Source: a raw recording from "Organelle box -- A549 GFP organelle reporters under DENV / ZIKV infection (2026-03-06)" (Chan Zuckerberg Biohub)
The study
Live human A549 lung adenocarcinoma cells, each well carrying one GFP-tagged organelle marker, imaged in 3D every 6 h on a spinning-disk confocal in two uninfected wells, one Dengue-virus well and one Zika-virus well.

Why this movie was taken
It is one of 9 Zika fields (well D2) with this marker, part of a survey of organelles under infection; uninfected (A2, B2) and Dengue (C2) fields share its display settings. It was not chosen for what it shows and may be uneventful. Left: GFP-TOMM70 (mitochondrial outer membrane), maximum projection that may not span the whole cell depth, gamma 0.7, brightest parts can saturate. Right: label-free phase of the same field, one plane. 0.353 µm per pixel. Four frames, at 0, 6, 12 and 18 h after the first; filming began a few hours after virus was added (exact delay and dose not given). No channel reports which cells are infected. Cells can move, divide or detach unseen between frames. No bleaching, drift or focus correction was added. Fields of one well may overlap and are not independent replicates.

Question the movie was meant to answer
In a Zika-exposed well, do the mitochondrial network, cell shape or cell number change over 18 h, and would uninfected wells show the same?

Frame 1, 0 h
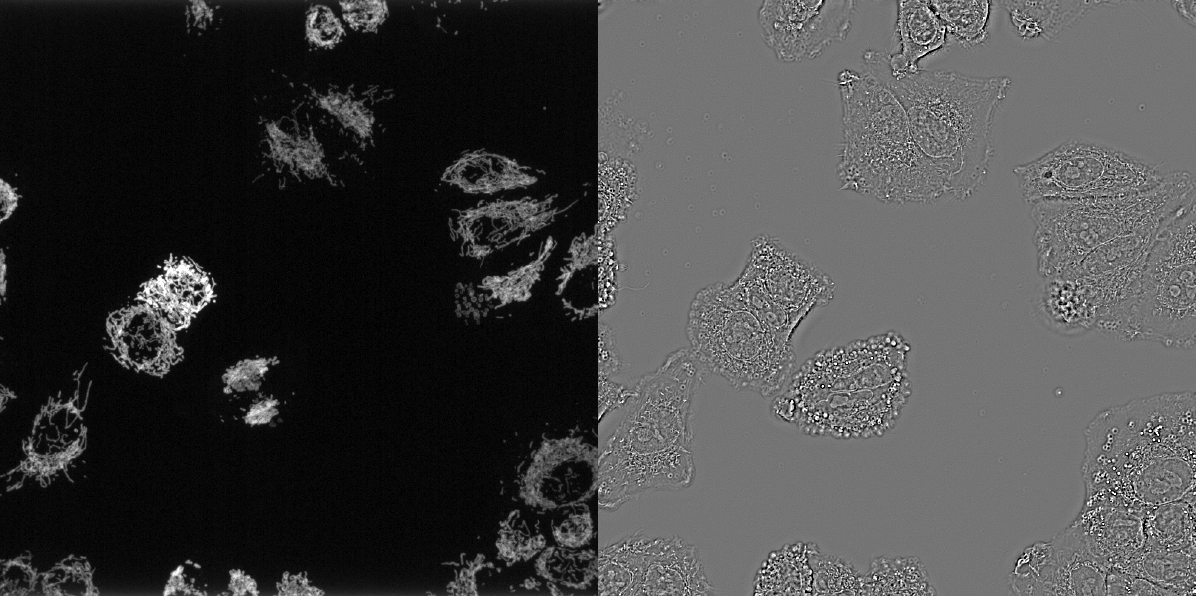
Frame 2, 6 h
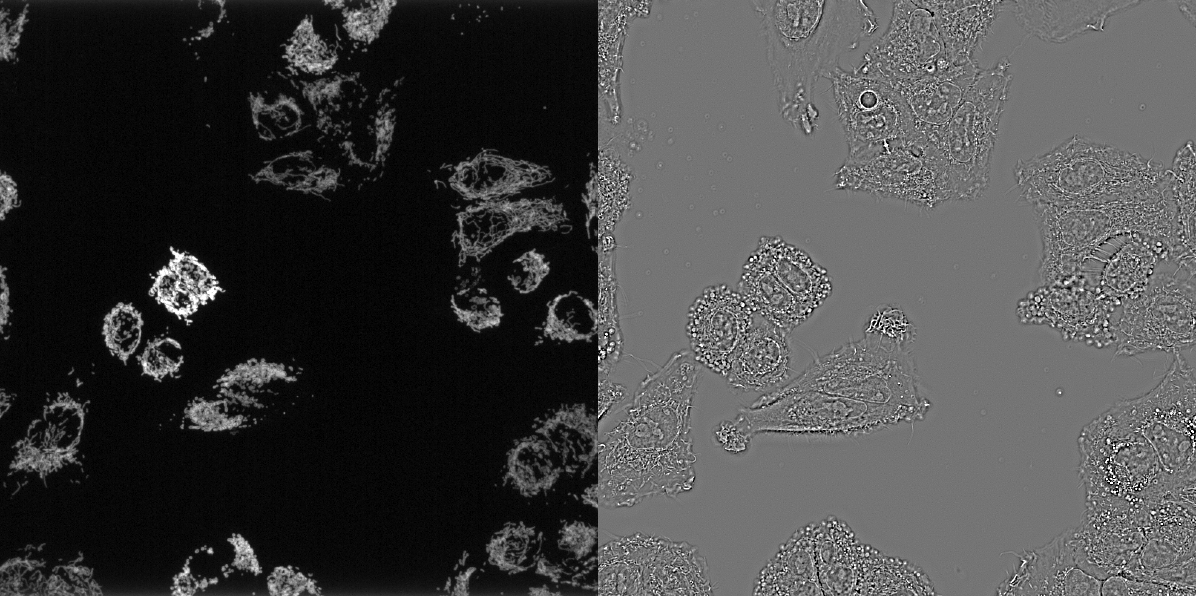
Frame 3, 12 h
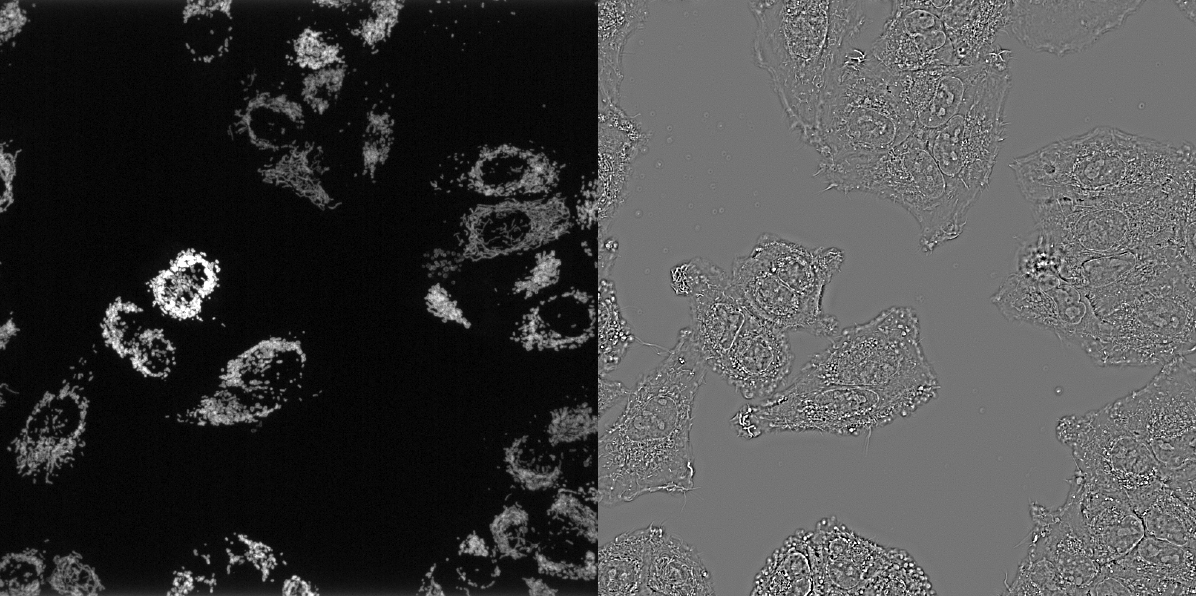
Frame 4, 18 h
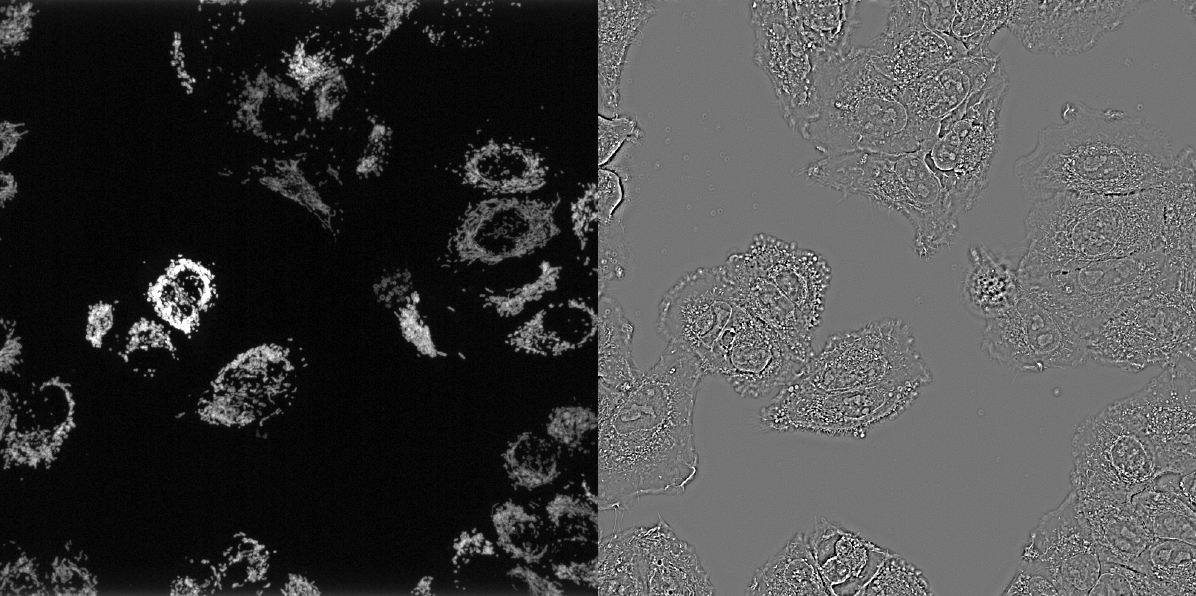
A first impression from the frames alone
A dim body of evenly spaced, ring-shaped mitochondria persists and ends up displaced with a neighbouring daughter. Frames: at 0 h a patch of separate, similar-sized rings with hollow centres lies beside a dense tubular network, and phase shows a coarsely granular rounded body. The rings are faint at 6 h, clear at 12 h and 18 h, and move outward mostly after 6 h while a stationary fluorescent speck in the same region hardly moves, so the shift is not stage drift. Knowledge: an outer-membrane marker draws swollen spherical mitochondria as rings; dying cells normally detach or are degraded. Inference: a cell remnant that keeps its outer membranes for up to 18 h, attached to or taken up by the daughter. The rings do not visibly shrink, cluster or vanish, which is unusual for a corpse under digestion. GFP-TOMM70 on vacuoles that are not mitochondria is also possible.

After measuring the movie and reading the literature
A dim cell remnant with swollen round mitochondria
One rounded, grainy body at the edge of a patch of lung cells shows dim, round, often hollow mitochondria at 0, 12 and 18 hours, and is most simply a dead or dying cell still stuck to its neighbours, although no test of death was possible.

What cannot be tested comes first: this dataset has no marker of death, membrane integrity, mitochondrial potential or infection, and I had no z-stack. The cause is therefore inferred, from one body in one field.

Dying cells usually detach or are cleared. Here a rounded, coarsely granular body about 16 µm wide, with no nucleus I can see, sits at the edge of a cell island and contains separate, dim, round GFP-TOMM70 objects. It is clear in 3 of 4 frames (0, 12, 18 h). The objects are about 2 µm wide including blur; 14 of 62 are hollow by a strict rule, more by eye. The body ends about 28 µm from its start, while static debris shifts by at most 2 px per interval.

Several parts of the finding did not hold. The rings are not more evenly spaced than chance. The steady mean brightness is largely forced by my threshold; the summed signal varied, 86/18/54/76, so only a large loss by 18 h is excluded. Rings and phase grains do not register. At 6 h few rings are seen, so passage of one body through that frame is an inference. The projection can merge depths, hide faint rings beside bright cells, and lay rings over a neighbour, so it cannot say whether the body is inside or outside.

The simplest account is a dead or dying cell, or fragment, with swollen mitochondria, stuck to the island and dragged by a neighbour (about 60%). A living or nucleus-free cell (15%) is kept open by extensions at 12 and 18 h; uptake by the neighbour (12%) by one or two rings within its crescent at 6 h.

In five other movies I found no second example. A phase-only screen that recovers this body in all four frames (ranks 4, 29, 31, 64 of 230) gave 0 similar bodies among the other 33 of the top 36, but one known frame lay below the part I viewed, so rarity is only suggested. Any link to Zika is untested, and an ordinary cell in an uninfected well also has swollen round mitochondria.

No paper accompanies the data. The nearest paper I opened estimates more than 24 h for the last stage of cell-in-cell death, with remnants visible (PMC5624876), so persistence alone is not surprising. What is left is one example with an outer-membrane label: a new case of a known kind. A z-stack with membrane and death dyes at short intervals would decide.

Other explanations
1. Living but stressed cell, or nucleus-free cytoplasm, about 15%. For: extensions, displacement, no clear GFP loss. Against: stays rounded and granular; extensions may be passive fibres.
2. Cell or corpse taken up by the neighbour, about 12%. For: one or two rings inside its mitochondrial crescent at 6 h, which a projection can also give by overlap. Against: at 12 and 18 h largely outside its visible mitochondria and nucleus; no vacuole resolved.
3. Different bodies at different times, about 8%. For: 6 h gaps and the weak 6 h frame. Against: like texture and size, and 0 of 33 other viewed granular candidates resemble it.
4. TOMM70-GFP on non-mitochondrial vacuoles, about 4%. No second marker.
5. Drift, focus or display artefact, about 1%. Debris shifts at most 2 px. Seven other granular phase patches viewed had no rings. The maximum projection cannot make rings from nothing, but it can merge objects at different depths, place the body's rings over a neighbour, and hide faint rings beside bright cells; this limits counts, spacing and inside/outside judgement.

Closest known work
Nearest, passages opened: PMC5624876, entosis in A431 and MCF7. Inner-cell mitochondria keep potential until stage III and lose it at stages IV-V; the last stage was estimated at over 24 h, with remnants visible. Same: a cell remnant lasting many hours with a neighbour. Differs: inside a vacuole, other lines, no outer-membrane rings followed.
PMC6120664, passages opened: U2OS outer membrane in apoptosis; discontinuous, crescent-like TOM20 when caspases are blocked. Differs: drug-induced, early, no remnant.
PMC8425930, passages opened: mitochondria enlarge in light-induced oncosis in HeLa. Differs: probe-induced.
Abstracts only: PMC5320486 (spherical mitochondria under oxidative stress), PMC7785723 (Zika and mitochondrial fragmentation in neural cells), PMC11390485 and PMC5712531 (epithelial corpse clearance).
Left as new: only one example of outer-membrane-labelled round mitochondria in an A549 remnant at 0, 12 and 18 h.

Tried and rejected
Ring template (a check crashed; a check did not separate the body from ordinary mitochondria); isotropic-blob clusters (top hits scattered dots); dim GFP times coarse phase (body at ranks 33, 52, 61 of 115, 6 h missed). These fail the positive control and support no absence claim. Even spacing: tested and dropped. Ring-grain correlation: none. Steady mean grey: dropped as evidence, because the threshold forces it. My first draft said neighbours stay nearly in place; the cell measured in a check shifted up to 17 px, so debris replaces it as drift reference. The first reader's 'stationary fluorescent speck' was not identified among the many small components. A sixth movie was refused. Literature searches 20, 21, 23, 26, 27, 30, 34 gave no direct match.

